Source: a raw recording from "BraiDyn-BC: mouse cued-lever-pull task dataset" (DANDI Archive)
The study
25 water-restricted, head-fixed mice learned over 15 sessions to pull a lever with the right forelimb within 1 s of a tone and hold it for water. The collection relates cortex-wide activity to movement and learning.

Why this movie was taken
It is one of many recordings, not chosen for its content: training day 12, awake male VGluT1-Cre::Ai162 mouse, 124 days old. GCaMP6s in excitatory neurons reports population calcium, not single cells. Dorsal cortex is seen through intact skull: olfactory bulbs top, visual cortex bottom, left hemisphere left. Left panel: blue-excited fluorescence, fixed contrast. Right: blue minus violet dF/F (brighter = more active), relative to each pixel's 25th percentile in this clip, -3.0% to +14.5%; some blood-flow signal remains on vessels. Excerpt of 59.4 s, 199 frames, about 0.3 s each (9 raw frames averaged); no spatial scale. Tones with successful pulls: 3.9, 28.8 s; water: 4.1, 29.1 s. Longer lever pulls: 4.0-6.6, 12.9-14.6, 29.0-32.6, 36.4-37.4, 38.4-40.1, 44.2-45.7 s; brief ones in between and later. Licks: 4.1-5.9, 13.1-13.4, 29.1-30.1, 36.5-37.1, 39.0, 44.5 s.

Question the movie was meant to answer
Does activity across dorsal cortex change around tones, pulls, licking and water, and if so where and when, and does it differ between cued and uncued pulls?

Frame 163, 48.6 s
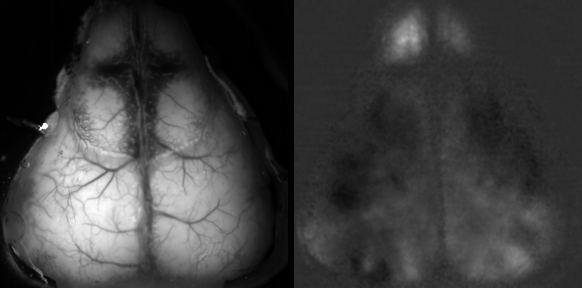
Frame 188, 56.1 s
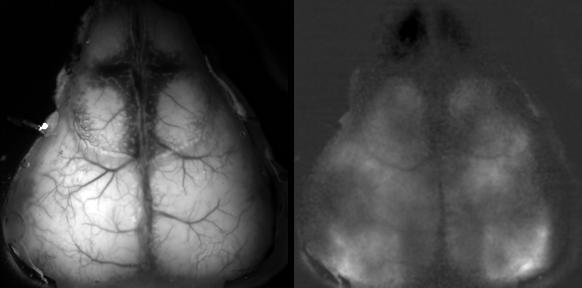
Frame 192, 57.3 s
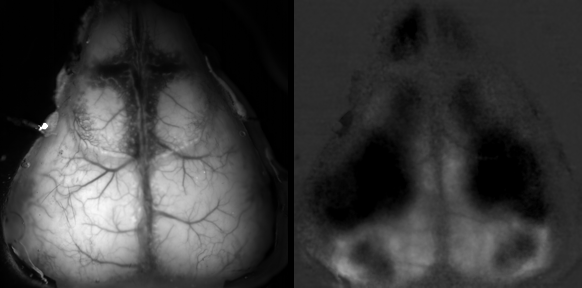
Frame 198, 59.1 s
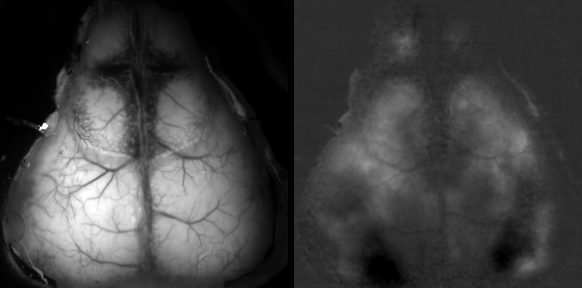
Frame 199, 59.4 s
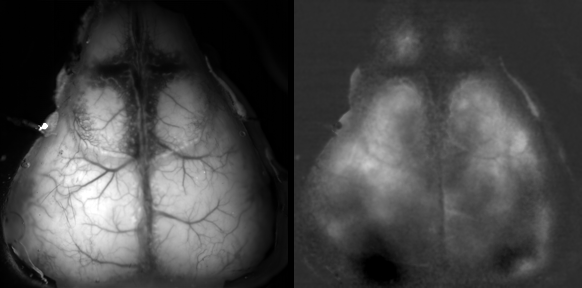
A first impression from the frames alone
Two-sided opposition: body map falls deeply below baseline while midline cortex gains signal. Seen: by 57.3-57.6 s limb and probable whisker cortex on both sides are the darkest tissue of the clip, with sharp borders, while strips beside the midline and medial posterior cortex brighten; the sinus itself stays dark. My notes record a weaker version at 42.6-43.5 s. Known: GCaMP decay can explain a fall but not the midline gain. Inference: a brief internal or disengaged state, or visual drive reaching midline cortex while thalamic input to the body map is withdrawn. The notes leaned on the drop also being in uncorrected fluorescence, but more blood volume darkens that too, so a haemodynamic share is not excluded.

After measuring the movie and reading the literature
Body-map cortex dips while midline cortex brightens
Once in this one-minute recording, for about a second, activity in the body-sensing cortex on both sides of an awake mouse fell to its lowest point while cortex along the midline brightened; blood flow explains little of it, its cause is untested, and only weaker look-alikes turn up in other awake recordings.

Near the end of this minute the mouse's dorsal cortex splits in two. Limb and probable whisker cortex on both sides go dark while strips beside the midline (probably retrosplenial) and medial visual cortex brighten, for about 1.2 s. This is one event in one movie; what caused it could not be tested without pupil, eyelid and body video.

The event is real. The corrected panel hits its display floor over 78-95% of the dark zone in frames 192-194, so I measured the unclipped blue panel. Somatosensory signal reaches -3.4% (left) and -3.3% (right), against next-lowest values of -1.4% and -2.0% elsewhere. The midline gain is ordinary in size; the depth of the fall and the opposite sign are not, as the two regions usually move together (r 0.76). With boxes drawn independently of the event map, it is the only bout that pairs the lowest 5% of somatosensory signal with above-median midline signal. Motion, lamp change and duplicated frames are excluded. Averaging nine frames cannot make opposite signs, though it hides onset order; the 59 s excerpt sets what counts as baseline, but not which moment is lowest.

The first reader left a blood-flow share open. Violet supplies at most about 0.5% of the fall, and about a second later rises about 1.2% in somatosensory cortex while staying down at the midline: blood volume apparently follows activity, with opposite signs. A mainly neural cause is well supported.

Repeats are weak. The strict box test finds one frame in 1 of 4 other awake movies; 10% finds 2 of 4; 25% finds 4 of 4; the anaesthetised movie 0 of 1 throughout. Whole-map matching is unspecific: shifted and unrelated maps match nearly as well. The earlier weak version in this movie fails the box test.

What drives it? Somatosensory signal follows body load in 5 of 5 awake movies (r 0.74-0.90), so a pause in movement is the plainest account. It does not fit well: load was near average, and somatosensory signal was 2.8% below the load-predicted value where residual SD is 0.76%. A visual burst comes first here, but visual lead is absent in the other four awake movies; pull preparation fits 2 of 5.

The source text read does not report it. The nearest opened paper, PMC9653484, describes medial/visual against motor cortex across sleep and wake and movement-linked somatosensory signal. What remains new is a single brief, deep example during a task. I rate it a well-measured new case of a known kind, cause unknown.

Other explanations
1. Blood volume as main cause: about 0.05. Violet is too small and its later changes look like a consequence.
2. Clipping, motion, lamp, splicing, averaging: about 0.02. Clipping shapes the black patches, but unclipped blue shows the fall.
3. GCaMP decay after the 55.7 s pull: explains a fall toward baseline, not the lowest level of the clip nor the midline gain; minor share.
4. Eye movement, blink or visual drive: about 0.2 as trigger. For: lateral visual cortex bright about 0.6 s earlier; in this movie visual signal leads map similarity by about 1.5 s (r 0.61, event frames included). Against: no such lead in the other four awake movies; imaging was in darkness.
5. Microsleep, REM-like or disengaged state: about 0.07. Retrosplenial/visual up with motor down resembles REM (PMC9653484), but it lasts 1.2 s between pulls at 55.7 and 59.4 s. Untested.
6. Pull preparation: about 0.08. Pre-pull similarity exceeds circular shift in 2 of 5 awake movies (day 2 rank 0.005, GC#119 0.011), not in the main movie (0.353), day 3 (0.253) or GC#87 (0.237); uncorrected for five tests.
7. Awake hippocampal ripple: untested; PMC9876570 reports voltage deactivation strongest in retrosplenial cortex, the opposite sign.

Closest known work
NEAREST: PMC9653484 (opened, passages). Cortex-wide GCaMP6s in head-fixed mice: retrosplenial/visual 'medial network' up and motor cortex down in REM; facial movement raises somatosensory and motor signal in wake; PC1 visual/RSP, PC2 somatosensory; active and quiet wake differ. Same: the medial/posterior versus somatomotor contrast. Different: sleep-wake states rather than one 1.2 s dip in an awake task; somatosensory cortex more active in NREM.
LEFT AS NEW: a single example of a brief, deep, bilateral S1 dip with midline gain during a task, with violet changes that follow it.
PMC5883328 (opened, passages): arousal depolarises then hyperpolarises V1 and auditory cortex, only hyperpolarises barrel cortex. Same: V1 and S1 opposite. Different: voltage, seconds-long, no retrosplenial strip in passages read.
PMC8285666 (opened, passages): learned, cue-locked suppression of orofacial sensorimotor cortex.
PMC9876570 (opened, passages): awake ripples with midline deactivation, opposite sign.
PMC11116703 (opened, passages): retrosplenial components dominate deep anaesthesia, least in wake.
PMC5328594 (opened, passages): spontaneous motifs; thalamic spiking linked to slow depression of cortical calcium.
PMC8186564 (opened, passages): anterior visual and midline areas lead before licks.
PMC7142160 (abstract only): association areas suppressed early in trials.

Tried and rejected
Blood flow as main cause; motion, duplicates, lamp.
MAP MATCHING IS WEAK EVIDENCE OF REPEATS: shifted or flipped event maps reach almost the same best correlation as the true map in several movies (day 2 0.79 v 0.85; GC#87 0.70 v 0.74; GC#119 0.79 v 0.80), and in the anaesthetised clip exceed it (0.75 v 0.57). A different map, main frame 7, finds equal or better matches in the other movies (0.69-0.90), the anaesthetised clip included (0.78). I therefore rely on the box test.
Stillness alone: failed in the main movie. The earlier corrected-signal figure of midline-minus-S1 against load in this movie (-0.70) included the event and clipped data; blue boxes without the last two bins give -0.22.
Consistent pull preparation: 2 of 5. Visual lead: main movie only.
One principal axis: the first five components explain 61% of the map when fitted to main frames before 186, 51-78% in the other awake movies, 59% anaesthetised.
Limits: other mice aligned with hand-picked landmarks; thresholds arbitrary; 'below baseline' means below each pixel's 25th percentile of a 59 s excerpt, though being the clip minimum does not depend on that; the rendering subtracts violet without the authors' regression; 0.3 s averaging hides onset order; areas not atlas-registered.

